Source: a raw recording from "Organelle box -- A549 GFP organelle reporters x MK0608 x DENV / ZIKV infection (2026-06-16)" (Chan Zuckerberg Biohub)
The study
Live A549 human lung adenocarcinoma cells, each well carrying one GFP organelle marker and one mCherry virus reporter, are filmed with or without dengue or Zika infection, and with MK-0608 (an inhibitor of viral genome replication) or DMSO vehicle.

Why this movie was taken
It is one of 16 fields of well D5 (Zika virus plus 30 uM MK-0608), part of a systematic collection and not chosen for what it shows. Companion wells are Zika with DMSO, and uninfected with either. Top left: GFP-TOMM20, mitochondrial outer membrane. Top right: label-free phase, one plane. Bottom left: mCherry reporter pAL17, a ZIKV translocation sensor; from general knowledge, such sensors are anchored in the endoplasmic reticulum and move to the nucleus when cut by the viral protease. Bottom right: merge, GFP green, mCherry magenta. Four frames at 0, 6, 12 and 18 h after the first; filming began a few hours after virus was added, dose not given. Spinning-disk confocal, 0.353 µm per pixel. GFP is a maximum projection that may miss part of the cell depth; gamma 0.7, bright parts can saturate; no bleaching, drift or focus correction. Cells can move, divide or detach unseen between frames.

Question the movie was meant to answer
With virus and MK-0608 present, where is the sensor signal in each cell, and do it, the mitochondria or the cells change over 18 h?

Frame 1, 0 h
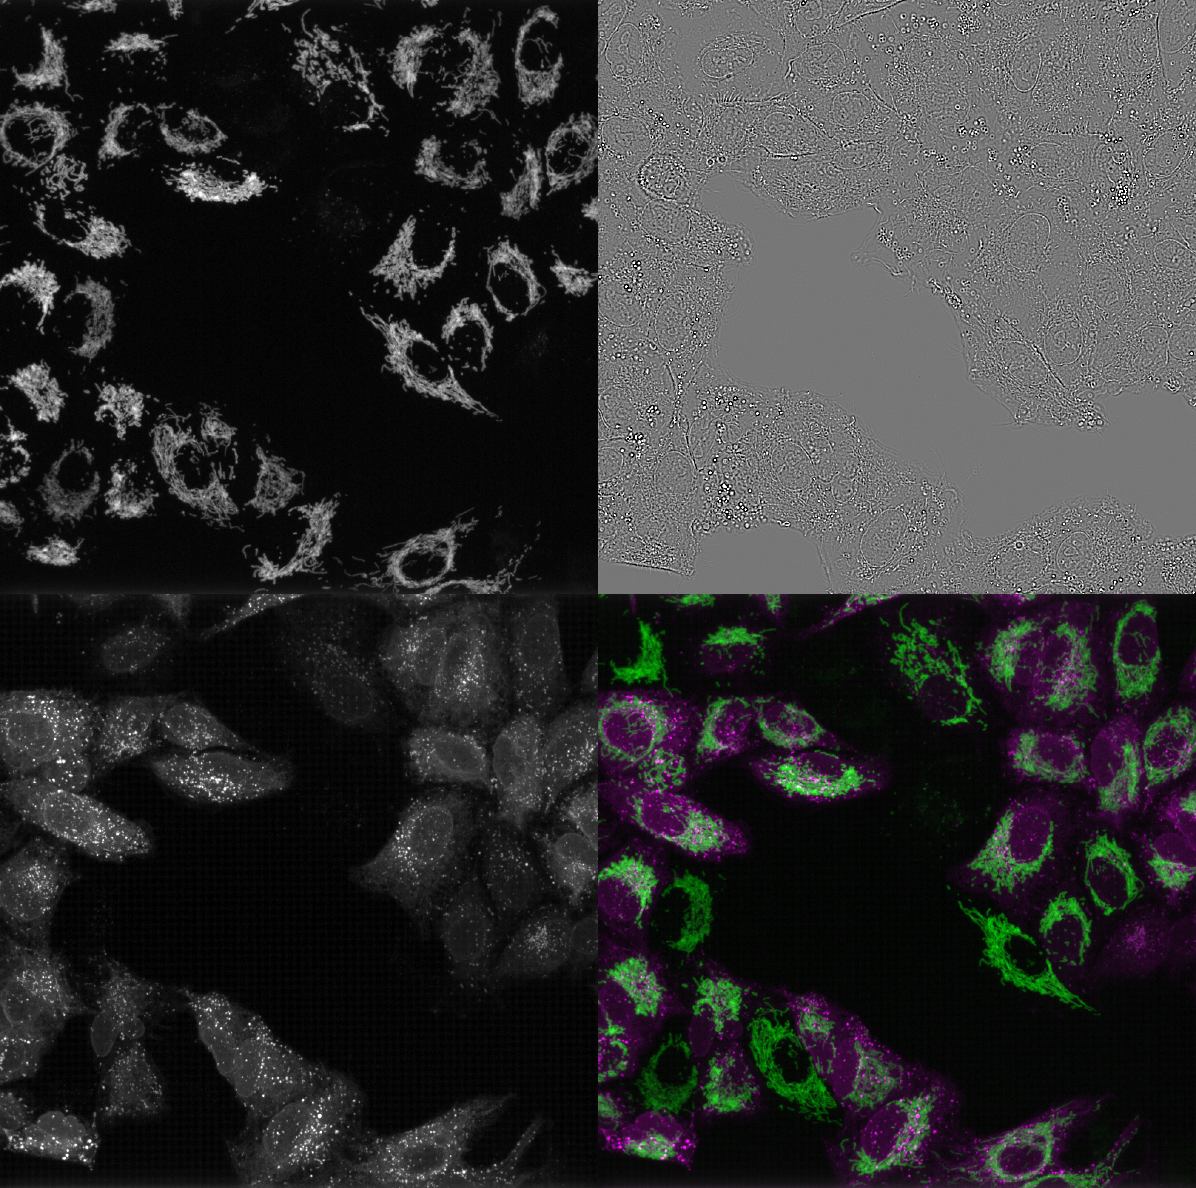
These A549 cells are flat lung epithelial cells whose mitochondria, outlined by TOMM20, normally fuse, divide and travel along microtubules. Zika virus enters, translates its RNA into a polyprotein at the endoplasmic reticulum, and cuts it with its NS2B-NS3 protease. That protease should also free the sensor to enter the nucleus. MK-0608, a nucleoside analogue, blocks the viral polymerase, so incoming genomes can still be translated but should not be amplified. The experiment therefore asks whether enough protease accumulates to move the sensor, and whether mitochondria and cells stay healthy.

At this first time point the cells look largely intact: most lie spread in sheets around an open gap, with one compact, phase-rounded cell in the left sheet that may be nearing division. Most mitochondria form threads packed beside or around the nucleus, with shorter pieces in some cells. The sensor fills the cell bodies as a haze, traces a fine rim around many nuclei as an endoplasmic reticulum protein would, and collects in bright puncta, perhaps aggregates or lysosomal mCherry. Nuclei are mostly level with or slightly dimmer than the cytoplasm. Uninfected companion cells show the same rim, puncta and faint nuclei, so this is the uncut baseline. Sensor level varies widely; several TOMM20-bright cells at the gap's edge have almost none and cannot report infection either way.

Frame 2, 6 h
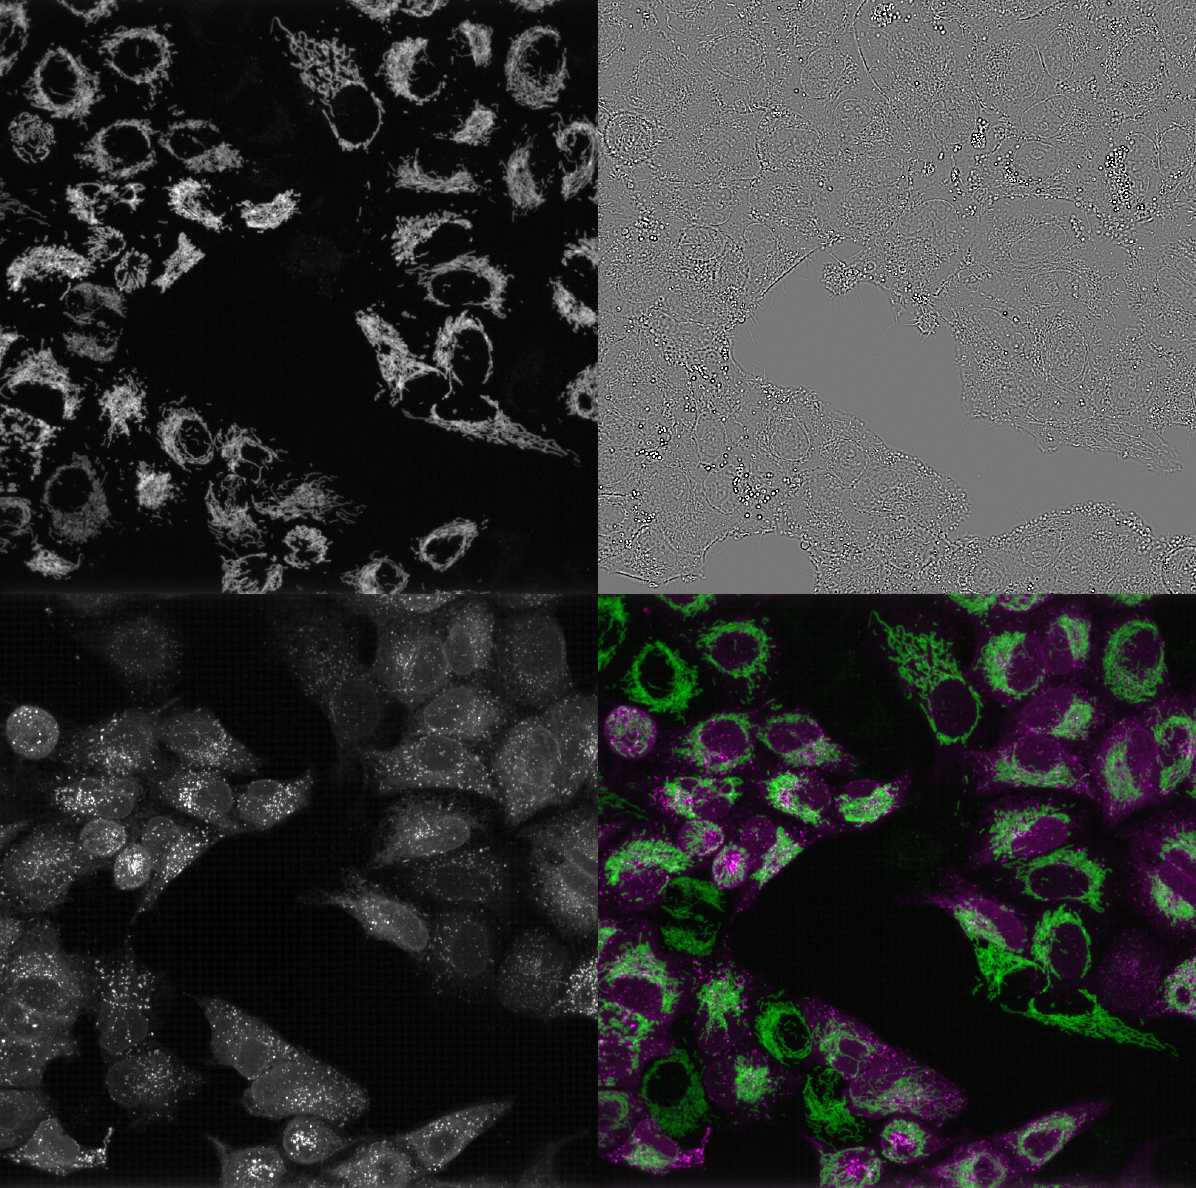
The cell sheets are still remodelling and probably proliferating. Cells along the gap's upper border have spread into it, and bare ground has fallen from about 18% to 11% of the field. On the far side, where one sensor-poor cell lay at 0 h, two now sit together, one stretched along the edge with long mitochondrial threads; a division in between is likely but was not caught. Several compact, rounded cells have appeared, including a touching pair in the left sheet whose short mitochondria are arranged radially or as a mesh. This pair may also be daughters, though rounding from stress would look similar. Their brighter sensor probably reflects thickness and crowding, so it should not be read as cleavage.

In flat cells, the sensor keeps its cytoplasmic haze and puncta. A few nuclei, including one beside the gap, are modestly brighter than the cytoplasm, but none dominates clearly. Uninfected cells look the same, and most cells given Zika without drug have hardly changed yet, so it is too early to credit MK-0608. Mitochondria remain mostly threadlike. One large, thinly spread upper cell, whose network was already open and curled at 0 h, now has longer, more continuous loops, so there is no widespread fragmentation.

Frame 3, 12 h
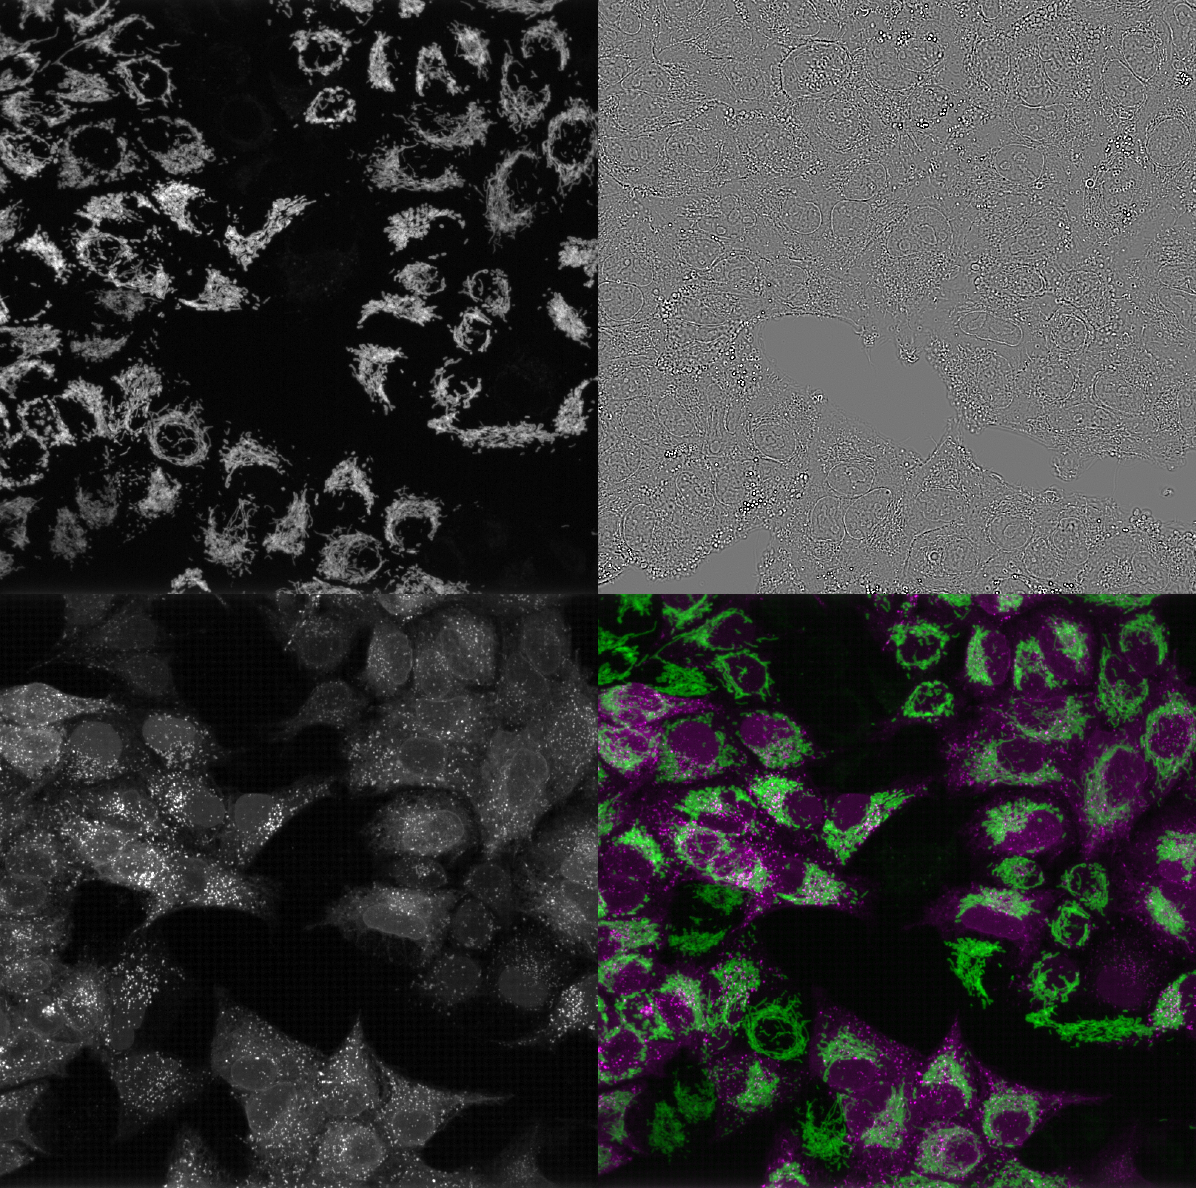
The sensor is starting to move into the nucleus in a few cells. A group in the upper left sheet has smooth nuclei standing above a thin cytoplasmic haze, while bright puncta persist outside them; most other nuclei are still level. Uninfected companion cells at this time show no such smooth, filled nuclei, so free mCherry or thickness is a poor explanation and early viral protease cleavage is likely. In the well given Zika without drug, many nuclei have already filled, so MK-0608 appears to be holding cleavage back without stopping it. In another cell line, a similar dengue sensor began to move about 8 h after infection [PMC9640912].

The cells are still closing the gap, and bare ground is down to about 5% of the field. A pointed protrusion from the lower sheet now meets the opposite side, nearly pinching the opening in two. The rounded cells of 6 h are no longer seen as such. Many probably flattened again, which favours recent division over lasting stress, although identities are uncertain. The looped-network cell is gone from its place, where two small cells with ring-like mitochondria now sit, and more small, compact cells lie right of the gap; some may be daughters.

Mitochondria look shorter in several left-sheet and gap-edge cells, including those with nuclear sensor, but also in neighbours with level sensor. Threads persist elsewhere, and across the field mitochondria are about as threadlike as at 6 h.

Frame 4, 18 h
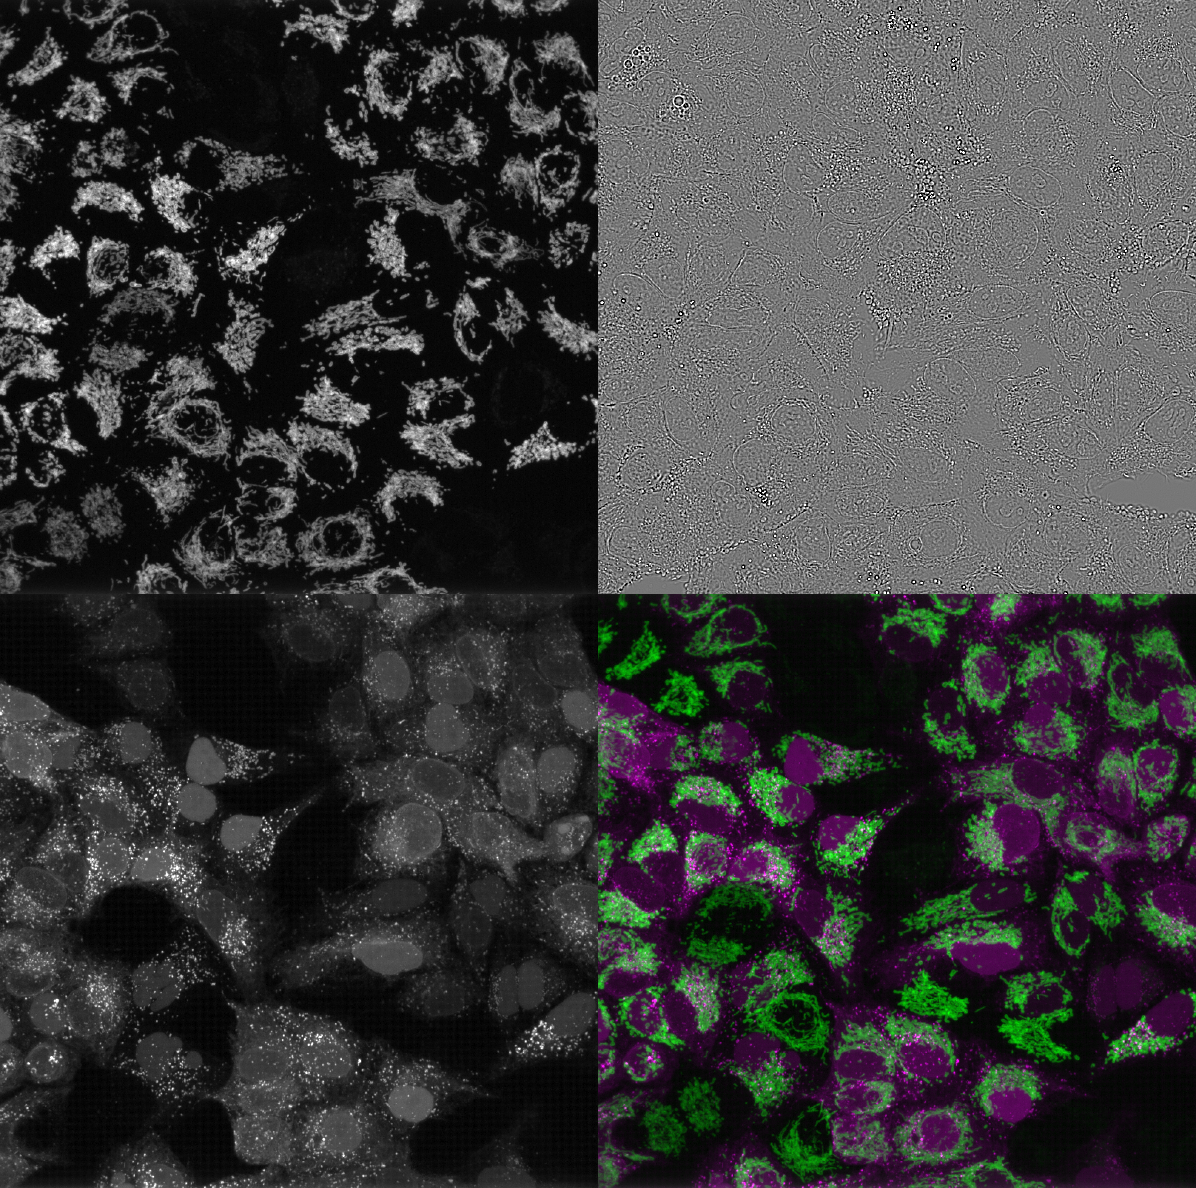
The sensor has now moved into the nucleus in many cells across the field. Neighbours in the upper left sheet, several cells in the upper right sheet, one by the closing gap and others lower down have smooth nuclei above a thin cytoplasmic haze, while puncta stay outside. About a quarter of the nuclei measured exceed their surroundings by half or more, against about one in twenty before. Thickness explains this poorly, because nearby nuclei remain level. Accumulating free mCherry explains it poorly too, because uninfected cells, with or without drug, show almost no such nuclei at this time. Viral protease cleavage is therefore the likely cause. Cells given Zika without drug show more and brighter filled nuclei, reached earlier, so MK-0608 seems to have delayed and reduced cleavage rather than prevented it. Translation of incoming genomes or incomplete polymerase block could supply the protease.

Mitochondria have become shorter and more granular across the field. Beside the gap, a nuclear-sensor cell has fragments while its dim-nucleus neighbour keeps threads, and across the cells a stronger nuclear sensor goes weakly with less threadlike mitochondria. Uninfected cells changed little and drug-free Zika cells changed more and sooner, so infection probably contributes; Zika also fragments mitochondria in neural stem cells by 24 h [PMC7785723]. The link is loose: some sensor-poor cells also have short rods.

The gap has nearly closed to small slits, and most cells remain spread and attached, without widespread death.

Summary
A549 cells carried TOMM20-marked mitochondria and a sensor expected to enter the nucleus when Zika NS2B-NS3 protease cuts it. MK-0608 should limit genome amplification, and so the supply of protease. At 0 h, spread cells surrounded an open gap, mitochondria were mostly threads, and the sensor formed a cytoplasmic haze, nuclear rims and puncta, as in uninfected cells. By 6 h, cells were advancing into the gap and compact pairs suggested recent division, but the sensor had not moved. At 12 h, the gap was nearly pinched in two and a few cells had smooth nuclei above their cytoplasm. By 18 h, many cells across the field had clearly nuclear sensor, while neighbours did not, and mitochondria had become shorter and more granular, unevenly. Bare ground fell from about 18% of the field to slits. Cells stayed mostly attached, so they kept migrating and probably proliferating without widespread death.

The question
Largely answered. The sensor was mainly cytoplasmic and punctate at 0 and 6 h, nuclear in a few cells at 12 h, and clearly nuclear in many, though not most, at 18 h. Other cells stayed level or had too little sensor to judge. Uninfected companion wells, with or without drug, showed no comparable shift, so the movement depends on infection and most likely reports protease. A well given Zika without drug shifted earlier and in more cells, so MK-0608 appears to delay and reduce cleavage, not abolish it. Mitochondria stayed mostly threadlike until 12 h and shortened by 18 h, with a weak link to nuclear sensor; uninfected cells changed little. The comparison rests on one well per condition and few fields, the protease itself was not measured, and six-hour gaps prevent secure tracking of individual cells.

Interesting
1. Nuclear sensor appeared despite 30 µM MK-0608, about one frame later than without drug. Incoming genomes may be translated into enough protease, or replication may be only partly blocked: in Vero cells the same compound (7-deaza-2'-C-methyladenosine) halved Zika RNA yield at about 10 µM [PMC4862633]. I am confident of the delay in these fields, not of its cause. Staining for NS3 and double-stranded RNA, with a higher dose, would separate these.

2. Sensor puncta persisted outside bright nuclei while the surrounding haze looked thin, and uninfected cells had puncta too. One pool may be cleavable and another trapped, perhaps as mCherry in lysosomes, where it is known to stay fluorescent [PMC3931630]. I am confident of the pattern, not its identity. Lysosome and ER co-labelling and a cleavage-resistant sensor would separate these.

3. One large upper cell had an open, curled mitochondrial network from 0 h, more continuous at 6 h, and two small cells with ring-like mitochondria occupied its place at 12 h. It may have divided. Mitochondria elsewhere hyperfuse between G1 and S and fragment on entering mitosis [PMC4441460], but the open network may equally reflect a thinly spread cell, and so short a lead before division fits G1-S poorly. Confidence is low because the division was unseen. Imaging every few minutes with a cell-cycle reporter would test it.

